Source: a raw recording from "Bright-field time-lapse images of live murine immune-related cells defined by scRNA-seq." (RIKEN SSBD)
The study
The depositors filmed single live mouse cells without labels, then isolated each with an automated cell picker and profiled it by single-cell RNA sequencing, which gave its type. One set covers three cell lines (T cell, leukemia, hematopoietic progenitor); the other covers primary blood CD4+ T, CD8+ T and B cells.

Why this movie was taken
It is one of many recordings in a collection pairing the live appearance of single cells with sequencing-defined types; it was not chosen for any event. This cell was assigned to the T cell line; the three lines were imaged as a mixture (inferred from the file name). Greyscale transmitted light, one focal plane, Nikon Ti2-E, 20x objective; brightness is optical contrast and depends on focus, not a reporter. 30 frames, 1 min apart, 0 to 29 min. The field is a 32 x 32 µm crop, enlarged 4x from 100 x 100 pixels (0.08 µm per pixel as shown), with fixed contrast and no averaging. The crop appears re-centred on the cell in each frame (inferred), so travel cannot be read. No treatment or control is recorded; medium, temperature and substrate are unknown.

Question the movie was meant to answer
What do the outline, size and internal texture of this cell look like over 29 min, and do they change?

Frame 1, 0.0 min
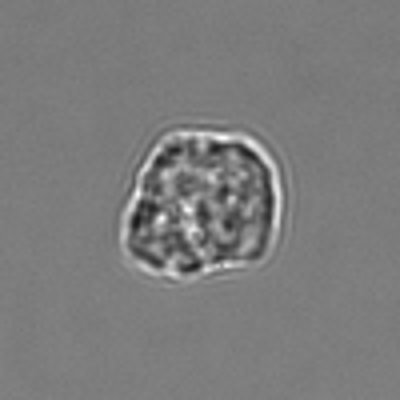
This is a single mouse T-lineage line cell, about 12 to 13 µm across, clearly larger than a resting blood T cell (typically 6 to 8 µm) and in keeping with a cycling line that maintains a large cytoplasm. In lymphoid cells generally, a thin actomyosin cortex under the membrane sets the outline. Tension pulls the cell round, while local actin assembly or weakened membrane-cortex attachment pushes out ruffles or blebs. A large nucleus usually fills much of the interior, with mitochondria, vesicles and the centrosome crowded around it. With no label, contrast comes only from refractive index and focus, so individual organelles cannot be named.

At the start the cell is intact but not spherical. Its margin is continuous and sharp, with a smoothly curved side opposite a shallow indentation that sets off a broad basal lobe, and a flattened to slightly concave underside. Such corners suggest uneven cortical tension or weak adhesion, though one frame cannot separate these. The interior is densely granular, with no resolvable nuclear border, cleavage furrow or large detached blebs, so nothing points to division or advanced death. The recording asks whether this outline, size and texture hold or remodel over 29 minutes; migration cannot be judged, since the crop seems to follow the cell.

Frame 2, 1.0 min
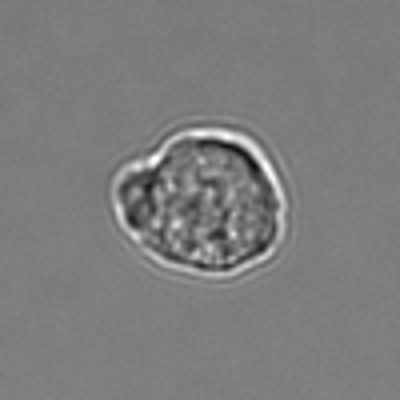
The cell remodels its outline within a single minute, so the irregular shape at the start was a passing state of an active cortex and not a fixed form. The flattened, slightly concave margin now bulges outward, and the main body has become a smoother dome. On the side of the earlier shallow indentation, a rounded lobe 3 to 4 µm wide stands off behind a much sharper notch. The cell is now about 14 µm along the lobe axis and slightly narrower across it, which suggests redistributed contents more than swelling.

Probably, actomyosin contraction at the notch and over the body pushes cytoplasm into a patch of weaker cortex, or local actin assembly drives the lobe out. The lobe holds textured material, unlike the clear cytoplasm typical of a fresh bleb. Alternatively, the earlier broad lobe was carried round as the cell rolled. The granules cannot be matched one to one, and their finer look may reflect rolling or a focus shift.

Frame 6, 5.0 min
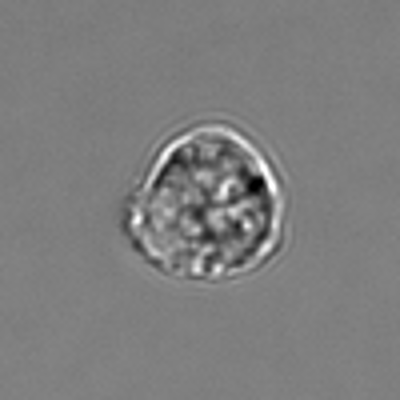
The cell keeps its lobe for about three minutes, then withdraws most of it and rounds up. The lobe first broadens until its granular contents run continuously into the body, narrows again by 4 min, and by 5 min is only a low, rough bump. The cell is now a dome about 12 µm both ways. It has lost about 2 µm along the former lobe axis with little gain across it, and its outline encloses roughly a tenth less area than at 1 min. With no shed fragment in view, cytoplasm has probably moved into a taller body, though one focal plane cannot exclude a small loss of volume.

In cytotoxic T cells with reduced Arp3, blebs expand over about 19 s and retract over about 32 s (PMC7028084). A lobe present for three minutes is therefore more likely a contractile bulge or a short-lived protrusion, although successive blebs at one place would look alike at one frame per minute. Its staying in place until 4 min weakens the rolling explanation, although rotation could still hide part of it at the end.

A dense spot beneath the margin opposite the lobe shifts about 4 µm along the cortex from 3 to 5 min, through internal transport or slight rolling. The coarser texture and rougher basal margin could reflect surface ruffling, or a change in focal height.

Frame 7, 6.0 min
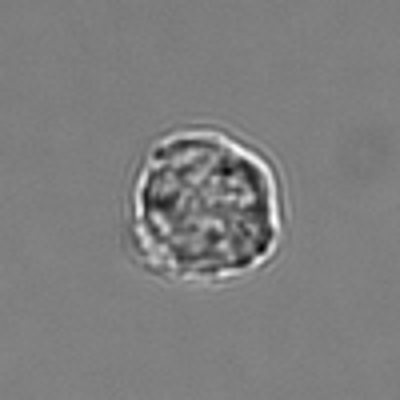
The cell finishes absorbing its lobe and becomes more compact, but its cortex still does not settle into an even sphere. The leftover bump gives way to a smooth margin, and the cell spans about 12 µm both ways, as it did a minute earlier. The outline encloses nearly the same area as before, so the last of the bump was taken in without any further shrinkage and with no shed fragment, which fits a small rearrangement of cytoplasm at the surface.

The domed end flattens and the neighbouring shoulder straightens into a facet between two blunt corners, probably because cortical tension is uneven. Roughness at the base is replaced by a beaded, double-edged strip about 4 µm long beside the former lobe site. This may be folded membrane left by the retraction, or the old bump carried round by a small roll.

The single dense spot is no longer identifiable: several smaller ones lie elsewhere, and none can be matched to it. Its earlier 4 µm shift is therefore weak evidence for transport.

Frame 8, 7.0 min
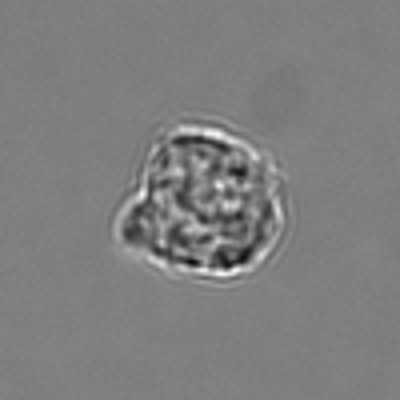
The cell pushes out a second lobe within a minute, so the compact shape at 6 min was a pause between shape changes. The lobe, about 5 µm wide at its base and 2 to 2.5 µm proud of the body, rises where the beaded strip lay, beside the first lobe's site, and a notch marks one side. The cell lengthens to about 13.5 µm along the lobe axis while staying just under 12 µm across. Some apparent gain in area could come from the body flattening or from a focus change, so swelling is not shown.

The strip may have been slack, folded membrane over a weakly supported cortex, which contraction elsewhere then filled with cytoplasm; local actin assembly is an alternative. The lobe holds textured material, like the first. Its return near the same place hints at a lasting cortical asymmetry, though rolling could mislead.

On the opposite side, the smooth facet has become rounded, and a short stretch of margin beside it is now broken and beaded, perhaps new ruffling.

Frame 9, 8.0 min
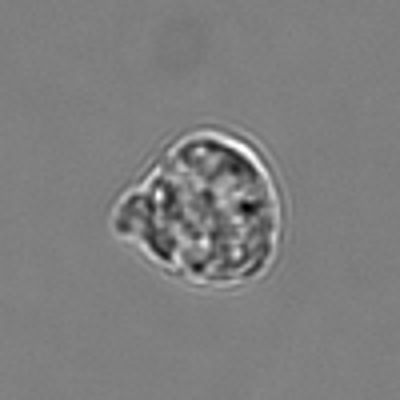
The cell still carries its second lobe a minute later, but with a new shape. In cytotoxic T cells with reduced Arp3, a bleb expands and retracts in under a minute (PMC7028084), so either this lobe is longer-lived than a typical bleb or a second outgrowth has replaced it at the same place; one frame per minute cannot separate these. The lobe's base narrows from about 5 to 4 µm while its tip stays roughly 2 µm proud. The notch on one flank opens into a nearly straight slope as the opposite flank becomes concave. Probably, cortical contraction has shifted from one side of the neck to the other, though a slight roll could tilt the lobe similarly.

The body rounds into a smooth dome opposite the lobe, and the beaded margin there disappears, so any ruffle was brief or went out of focus. Overall length stays near 13.5 µm and width rises slightly to about 12 µm, too little to show swelling. The margin now looks broken beside the lobe and at the base, perhaps from folded membrane or local focus. The interior remains granular, with rearranged spots that cannot be tracked, and nothing resembles a cleavage furrow.

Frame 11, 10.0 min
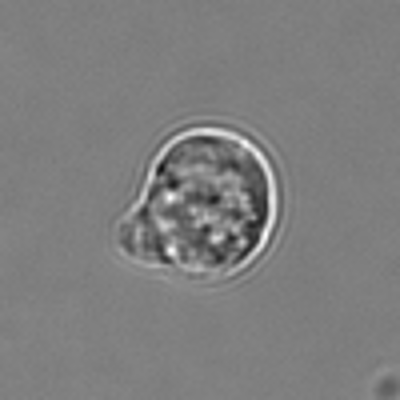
The cell withdraws most of its second lobe by 9 min, then extends a third from nearly the same flank by 10 min. At 9 min it is about 12.5 µm both ways, with a low, ragged bump over dark gaps where the lobe stood, and a blunt apex with a paler, less granular cap under its margin. By 10 min the apex has relaxed into a smooth dome, and the cell is about 13.3 µm along its new lobe, which is 5 to 6 µm wide at the base and 3 µm long.

Repeated outgrowth strengthens the case for a lasting weak or polarised cortical region, probably filled by contraction elsewhere. Rolling or a focus change could still hide or reveal part of a persistent lobe. Because the second lobe was never fully absorbed, the third may be the same bulge refilled. The latest lobe is finely textured, and a curved boundary separates it from the granular body, perhaps a neck constriction or the edge of the organelle-rich interior.

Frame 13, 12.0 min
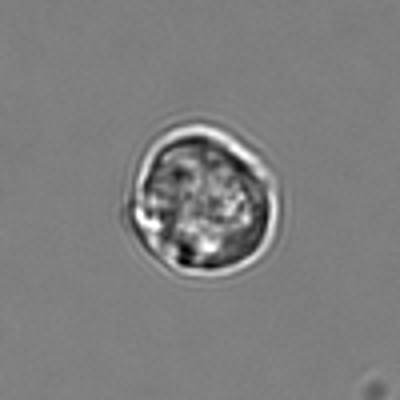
The cell withdraws its third lobe and returns to a compact shape much like that at 6 min, so it is cycling between lobed and rounded states without drifting toward either. At 11 min the lobe is shorter and blunter, about 5 µm wide and 2 µm proud. By 12 min it lies flush with the body, and the cell measures about 11.6 by 12 µm, down from nearly 14 µm along its long axis. No shed fragment is visible, so a taller, rounder body probably holds the returned cytoplasm.

On the opposite side, a smooth, finely textured shoulder swells at 11 min beside a newly straightened margin. It is mostly drawn back by 12 min, when the neighbouring margin is a flat facet. Contraction there may have briefly pushed cytoplasm outward, so cortical activity is not confined to the lobe flank.

Strong bright and dark patches now lie under the former lobe site, perhaps folded membrane or crowded organelles. The thicker dark rim suggests that rounding or a focus shift also contributes.

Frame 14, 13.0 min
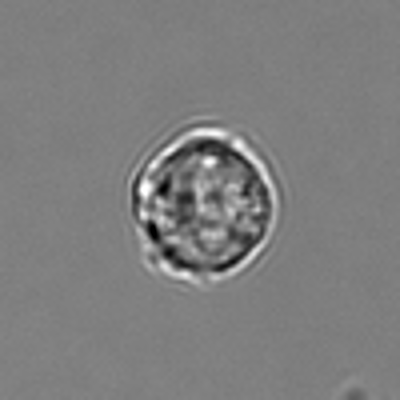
The cell stays compact for a second minute, at about 11.6 by 12 µm, so this rounded phase outlasts the one at 6 min, which gave way to a lobe within a minute. Its cortex is still active. The flat facet opposite the lobe flank bulges into a gentle curve, while the margins on both sides of the cell between that region and the lobe flank straighten. Tension has probably shifted around the cortex, though a slight roll could move the facets similarly.

At the former lobe site the smooth margin breaks up, and a faint, ragged fringe stands about 1 µm outside the dark inner rim. Its low contrast suggests thin membrane, perhaps a small ruffle or a fold left by retraction, with little cytoplasm in it. It resembles the beaded strip that preceded the second lobe, but whether it will fill is unknown.

The strong patches under this flank have rearranged within a minute, through organelle movement, rolling or focus, so none can be assigned to a lasting structure.

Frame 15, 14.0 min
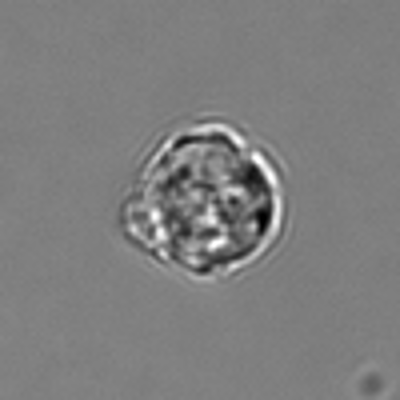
The cell ends its compact phase after about two minutes by extending a fourth lobe, about 4.5 µm wide at its base and 2 µm proud, again on the same flank. Its recurrence there supports a lasting cortical asymmetry, though rolling is not excluded. The lobe emerges beside the ragged fringe seen at 13 min, overlapping it only partly, and the fringe is replaced by a nearly straight flank. So the fringe may have been slack membrane that filled or was pulled taut, but it did not mark the exact outgrowth site.

The lobe contains strong granules and is notched on one side, so cytoplasm with organelles has probably been squeezed or carried into it. The cell now spans about 12.5 µm along the lobe axis and slightly less across.

Away from the lobe, the apex broadens into a blunt, finely textured cap with a break in the margin at its shoulder, resembling the one at 9 min. New dark patches under the margin opposite the lobe could reflect organelle rearrangement, rolling or focus.

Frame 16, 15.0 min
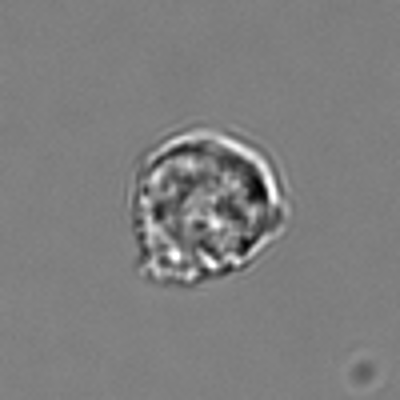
The cell does not simply retract its fourth lobe. Within a minute the notched lobe is replaced by a broad, ragged corner centred about 4 µm further along the cortex, toward the base. The former lobe flank becomes a nearly straight, beaded margin, and strong granules now lie inside the corner, so cytoplasm has probably been redirected there as the old lobe was drawn in. The beading suggests small ruffles or slack, folded membrane, though focus could exaggerate it.

The opposite side changes too: a small, low-contrast bump about 1 µm proud appears at a break in the margin, and the margin between it and the base pulls straight. The apical cap relaxes into a smooth dome. With outlines changing on several sides, a simple in-plane roll is unlikely to explain everything, but tilting remains possible.

The cell still spans about 12 µm each way, which favours redistributed contents over swelling. The active region now looks broader and more mobile than a fixed weak patch.

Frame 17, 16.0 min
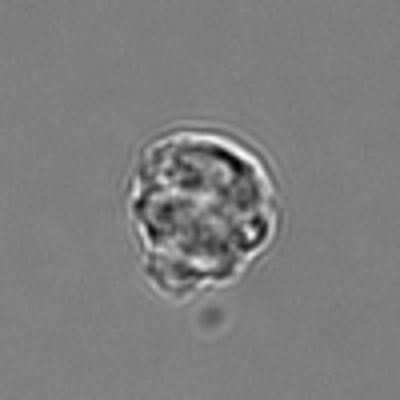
The cell turns its ragged basal corner into a distinct lobe within a minute, so the activity that moved toward the base at 15 min now produces a real protrusion. The lobe is about 4 µm wide and projects 1.5 µm beyond the neighbouring base, with a shallow notch on each side. The cell lengthens to about 13.5 µm while staying near 11.5 µm across, which again suggests redistributed contents. Probably, contraction beside the lobe fills slack membrane, although tilting or focus could sharpen its edge.

The former lobe flank changes from a beaded margin to smoother segments separated by small indentations, while the shoulder above it becomes finely textured and irregular. Opposite, the small bump is drawn in and the margin rounds. A dark-rimmed, bright-centred structure 2 to 3 µm across appears just inside; it could be folded membrane, a vesicle or crowded organelles.

The blurred particle near the base is probably not shed material, since a similar one lay well away from the cell a minute earlier.

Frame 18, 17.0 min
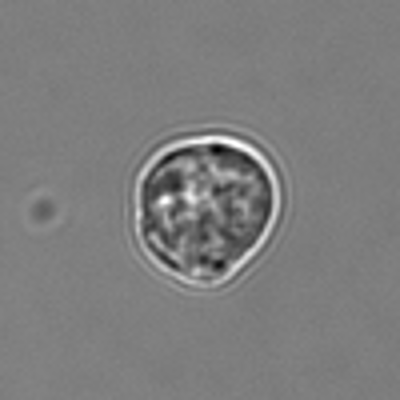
The cell takes in its basal lobe and smooths almost its whole outline within a minute, returning to the compact state seen at 12 min. It shortens from about 13.5 to about 12 µm along the lobe axis while staying near 11.6 µm across, so cytoplasm was probably drawn into a taller, rounder body. The ragged shoulder and indented flank have also become a continuous margin, which suggests tension rose across much of the cortex and took up slack membrane. The even, thicker rim fits rounding, but a focus shift could have smoothed fine edge detail.

Rounding is incomplete: two nearly straight margins meet at a blunt basal corner, probably a remnant of the lobe or a region of uneven tension. A dark slit about 3 µm long lies just under one of them, perhaps infolded membrane or a gap beneath the cortex.

The dark-rimmed structure is no longer recognisable, so it was short-lived, moved or left the focal plane.

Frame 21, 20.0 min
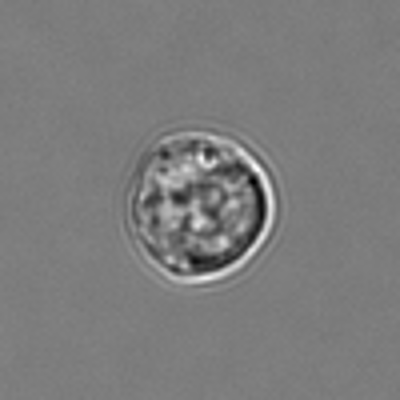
The cell now holds its longest lobe-free phase so far, at least three minutes, but its cortex keeps working. By 18 min it has absorbed the blunt basal corner and become almost circular, about 12.5 µm across, completing the rounding left unfinished at 17 min, probably because cortical tension evened out. That balance is brief: at 19 min two flattened margins meet at a low corner on the side opposite the former lobe flank. By 20 min this has relaxed into a smooth curve while a new blunt corner forms at the base.

The footprint does not stay constant. By 20 min the cell has narrowed to about 11 µm while remaining about 12 µm tall, and its outline encloses some 13 to 15% less area than at 19 min. The body may have contracted upward, but the flank that carried the first four lobes is now thin, uneven and low in contrast, so a tilted or flatter edge there could hide part of the cell. That flank still differs from the rest of the margin even without a lobe, which fits a lasting asymmetry.

The dark slit is gone by 18 min, so it was probably a transient fold. Bright spots beneath that flank at 18 and 19 min give way to a ringed spot near the apex, possibly a vesicle, but none can be tracked.

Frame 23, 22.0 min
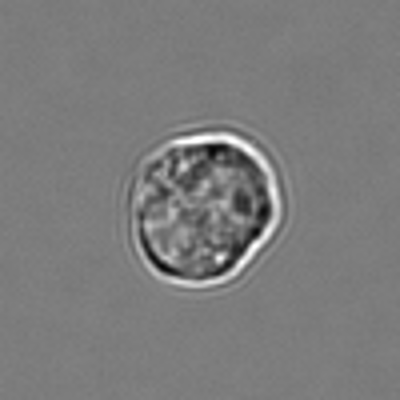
The cell stays free of lobes for a further two minutes, but its cortex changes from nearly round to faceted. At 21 min two opposite margins flatten, one with a shallow indentation at the shoulder, and the cell becomes slightly oval, about 13 by 11 µm. By 22 min the apex has flattened, and the side that was smoothly curved at 20 min has a blunt corner again, roughly where the 19 min corner stood, above a slightly concave facet about 4 µm long. Probably, cortical contraction is shifting between patches without forcing out a lobe. The outline, still small at 21 min, regains roughly a tenth of its area by 22 min, so the narrowing at 20 min was temporary; flattening or the return of a faint edge into focus explains this more simply than swelling.

Meanwhile, the basal corner rounds off. The lower part of the thin, low-contrast margin gains a sharp dark rim while its upper part stays faint, so that weakness was at least partly temporary, through flattening, folding, tilt or focus. The ringed spot near the apex is no longer identifiable. A bright spot near the margin at 21 min may be the one near the base at 22 min, but identity is unproven.

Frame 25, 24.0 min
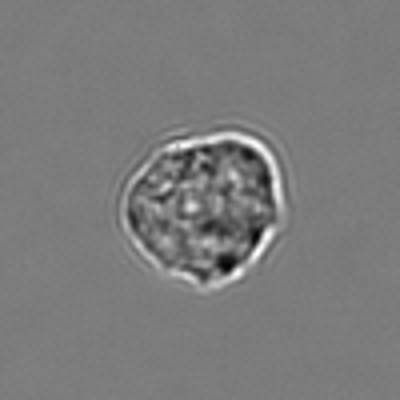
The cell remains free of a large lobe, but its cortex first evens out and then becomes strongly angular. At 23 min the corner opposite the low-contrast margin relaxes and its concave facet rounds out. By 24 min a corner is back near that site, now with a small notch and a break in the rim, while the base forms a pointed projection about 1 µm long beside a shallow indentation. The corner's return hints at a recurring site of uneven tension. The basal point could be slack membrane pinched up by contraction beside it, or a small actin-driven protrusion.

The low-contrast margin becomes wide and ragged at 23 min, then gains a continuous rim and bulges into a blunt wedge at 24 min. Slack or folded membrane was probably pushed out by cytoplasm, though tilt or focus could contribute. The cell now spans nearly 13 µm both ways, up from about 12 µm, but flattening could explain this without swelling. New dark patches inside the base cannot be identified.

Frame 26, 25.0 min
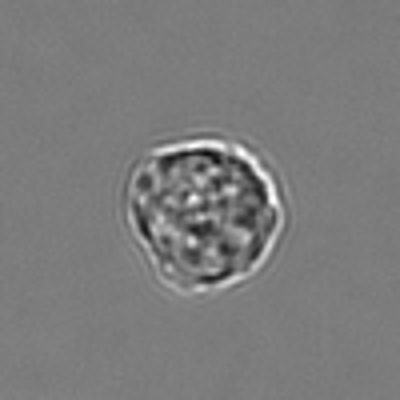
The cell trades its sharp angles for shallow pockets around a rounder granular interior, so cortical activity continues without a large lobe. The basal point broadens within a minute into a low bulge about 4 to 5 µm wide, and the notched corner becomes a blunt corner with a continuous rim. In both places a curved inner boundary separates the granular body from a thin, paler zone about 1 µm deep. A third pocket, at the shoulder on the side of the former wedge, holds a round dark spot just over 1 µm across, perhaps a vesicle or membrane fold.

Probably, the organelle-rich interior has drawn inward while slack membrane or weakly attached cortex fills with more fluid cytoplasm, as in shallow blebs; thin actin-based ruffles are an alternative. The cell narrows slightly to about 12.3 µm both ways, giving no sign of sustained swelling. Granules look crisper and dark crescents appear under the rim, so a focus shift may have sharpened these boundaries.

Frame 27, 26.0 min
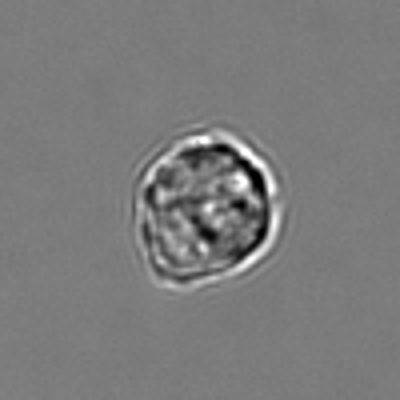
The cell closes two of its three shallow pockets within a minute and keeps the basal one in altered form. The corner opposite the former wedge and the spotted shoulder pocket both merge into a smoother margin, probably as cortical tension draws slack membrane back against the granular interior. The round dark spot gives way to a more diffuse patch just inside the shoulder, which may be the same structure out of focus.

At the base, a nearly continuous double contour, about 1 µm apart, now follows the corner and the neighbouring flank. A membrane fold or thin cytoplasmic rim is plausible, and its persistence weakens the idea that focus alone created the 25 min boundary.

The apex sharpens as the cell narrows to about 11.5 µm and lengthens to 13 µm, so contents were probably redistributed. A dark line about 4 to 5 µm long crosses part of the interior without paired indentations, so it is not evidence of cleavage. Coarser patches and a heavy dark rim suggest that rounding or focus also changed.

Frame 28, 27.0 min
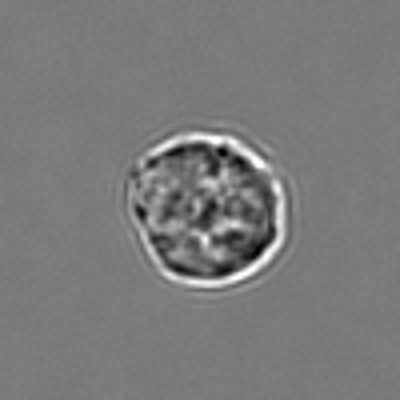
The cell closes its last basal pocket within a minute and returns to a compact shape, about 12.5 µm both ways. The basal corner and its double contour give way to a smooth base with one thick rim, while the flank above straightens. Cortical tension has probably drawn the fold or thin cytoplasmic rim back against the body. The cell shortens slightly along its former long axis and widens by about 1 µm across it, and its outline encloses roughly a tenth more area than at 26 min. Probably the body has flattened as its contents spread sideways; one focal plane cannot show whether volume changed.

As the base smooths, the former wedge side bulges near the spotted shoulder. Its rim is thin and broken, with small dark spots along it, perhaps slack membrane or a weakly supported cortex filling as the base is drawn in. Opposite, the margin flattens into a facet about 4 µm long between blunt corners, so tension remains uneven.

The dark line across the interior is gone without any furrow forming, further weakening a division reading. Roll or tilt could explain some of this rearrangement.

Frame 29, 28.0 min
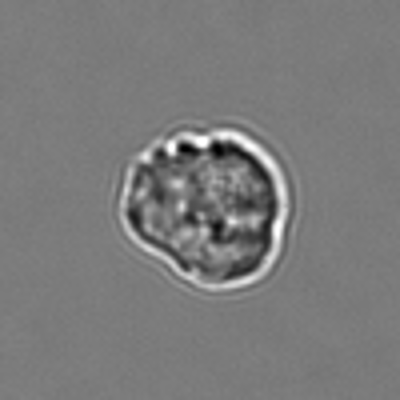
The cell fills the weak margin on its former wedge side within a minute, ending the brief compact phase. The thin, broken stretch seen at 27 min is now a broad, blunt bulge about 6 µm wide with a continuous rim, on the same flank as the first four lobes. A shallow concavity forms between it and the base, so contraction there probably pushed granular cytoplasm into slack membrane or weak cortex, as suggested at 27 min. The cell widens from about 12.5 to 13.5 µm and is about 13 µm tall, giving the largest outline so far; some flattening could explain this without swelling.

The shoulder above the bulge becomes scalloped over 6 to 7 µm, with bright and dark patches alternating along its rim, probably small ruffles or puckered membrane, though focus may exaggerate them. Opposite, the flat facet rounds out above a slight dent near its former lower corner. The two dents are shallow and unequal, with no furrow joining them, so they do not indicate cleavage. Part of the interior looks finer-grained, through rearrangement, tilt or focus.

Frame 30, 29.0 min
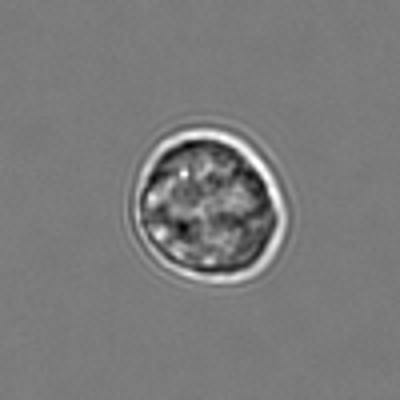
The cell ends the recording by drawing its bulge back within a minute and rounding up, another turn of the same cycle. The broad bulge on the former wedge side and the concavity below it merge into one smooth curve, and the scalloped shoulder becomes a continuous thick rim. Cortical tension has probably risen enough to take up slack membrane, so the scallops were short-lived ruffles or puckers. The cell narrows from about 13.5 to 12.3 µm and is about 12.3 µm tall, with no shed fragment, which fits a taller body holding the same contents.

Rounding is incomplete. Opposite, the slight dent is replaced by a blunt corner between two nearly straight margins, so tension is still uneven there. Interior patches look coarser and bright spots lie under the former bulge, through rearrangement, roll or focus.

Over 29 minutes, the cell repeatedly remodels its outline and apparent texture around a span of roughly 12 to 13 µm, without lasting growth, division or visible breakdown.

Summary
This T-lineage cell behaves as a soft body under an active cortex. Probably, actomyosin tension rounds it, while uneven contraction, weak membrane support or local actin assembly pushes out lobes. No label tests this.

Irregular at 0 min, the cell extends a lobe by 1 min and absorbs it by 5 to 6 min. Further lobes rise on nearly the same flank at 7 to 8, 10 to 11 and 14 min. Each is withdrawn within one to three minutes, and the cell is compact at 6 and 12 to 13 min. At 15 to 16 min activity moves toward the base and forms a basal lobe, absorbed by 17 min.

The cell then stays without a distinct lobe for about ten minutes: nearly round at 18 min, narrower at 20, faceted at 22, angular at 24 and edged with shallow pockets at 25 min. At 28 min a broad bulge fills the flank that carried the first four lobes, and it is drawn back by 29 min. The cell neither divides nor visibly breaks down.

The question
The outline changes continually, often within a minute, between lobed (8, 10, 16 min), angular (24 min) and nearly round (18, 29 min) forms. Size shows no lasting trend: the projected span is mostly 12 to 13 µm, ranging from about 11 to 14 µm along different axes. The enclosed area stays near 120 µm², apart from a dip of about a tenth at 20 to 21 min and a brief peak about 15% above it at 28 min. The interior stays granular, but its pattern at one minute cannot be matched to the next, even after allowing for rotation in the plane.

The movie answers clearly for outline and partly for size and texture. One focal plane cannot give volume, and tumbling, tilt or focus could account for textural change. Three other T-line cells in the set also changed facets and corners each minute, two of them with larger dents or bulges, but all were bigger, about 15 to 16 µm across. A progenitor-line cell behaved similarly, while a leukaemia-line cell was elongated with long extensions. Such remodelling is thus not peculiar to this cell or to T cells, and so few cells cannot define what is typical.

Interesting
1. The first four lobes arise on nearly the same flank, and the same flank is thin-rimmed at 20 to 23 min, wedge-shaped at 24 and bulging at 28 min. The brightest rim stays on the far side through most of the movie, a bias not shared in direction by the other recordings. This suggests a lasting polarity or weakly supported cortex. Confidence is moderate, because the interior cannot be tracked to exclude tumbling and the asymmetry could come from how the cell sits on the dish. Imaging F-actin, myosin, ezrin and the centrosome in 3D would test it; inhibiting ROCK or Arp2/3 would help separate contraction from actin-driven protrusion.

2. Distinct lobes pause after 16 min, but the average minute-to-minute displacement of the outline is the same before and after, about 0.3 µm. The cortex therefore did not quieten; its activity may have taken the form of facets and pockets. Confidence is low for any change of state: this is one cell, the 28 min bulge breaks the pause, and the pause could be chance. Longer recordings of many cells, started at different times after plating, would test this.

3. On the side opposite the lobe flank, a bump at 15 min and corners at 19, 22, 24, 25 and 29 min appear in similar positions. The base beside the lobe flank also forms corners or lobes at 15 to 16, 20 and 25 to 26 min. Persistent cortical defects or adhesions could hold these sites. Confidence is low, since the features differ and orientation is unknown. Surface-bead tracking with interference reflection imaging would distinguish a site on the cell from an attachment to the substrate.

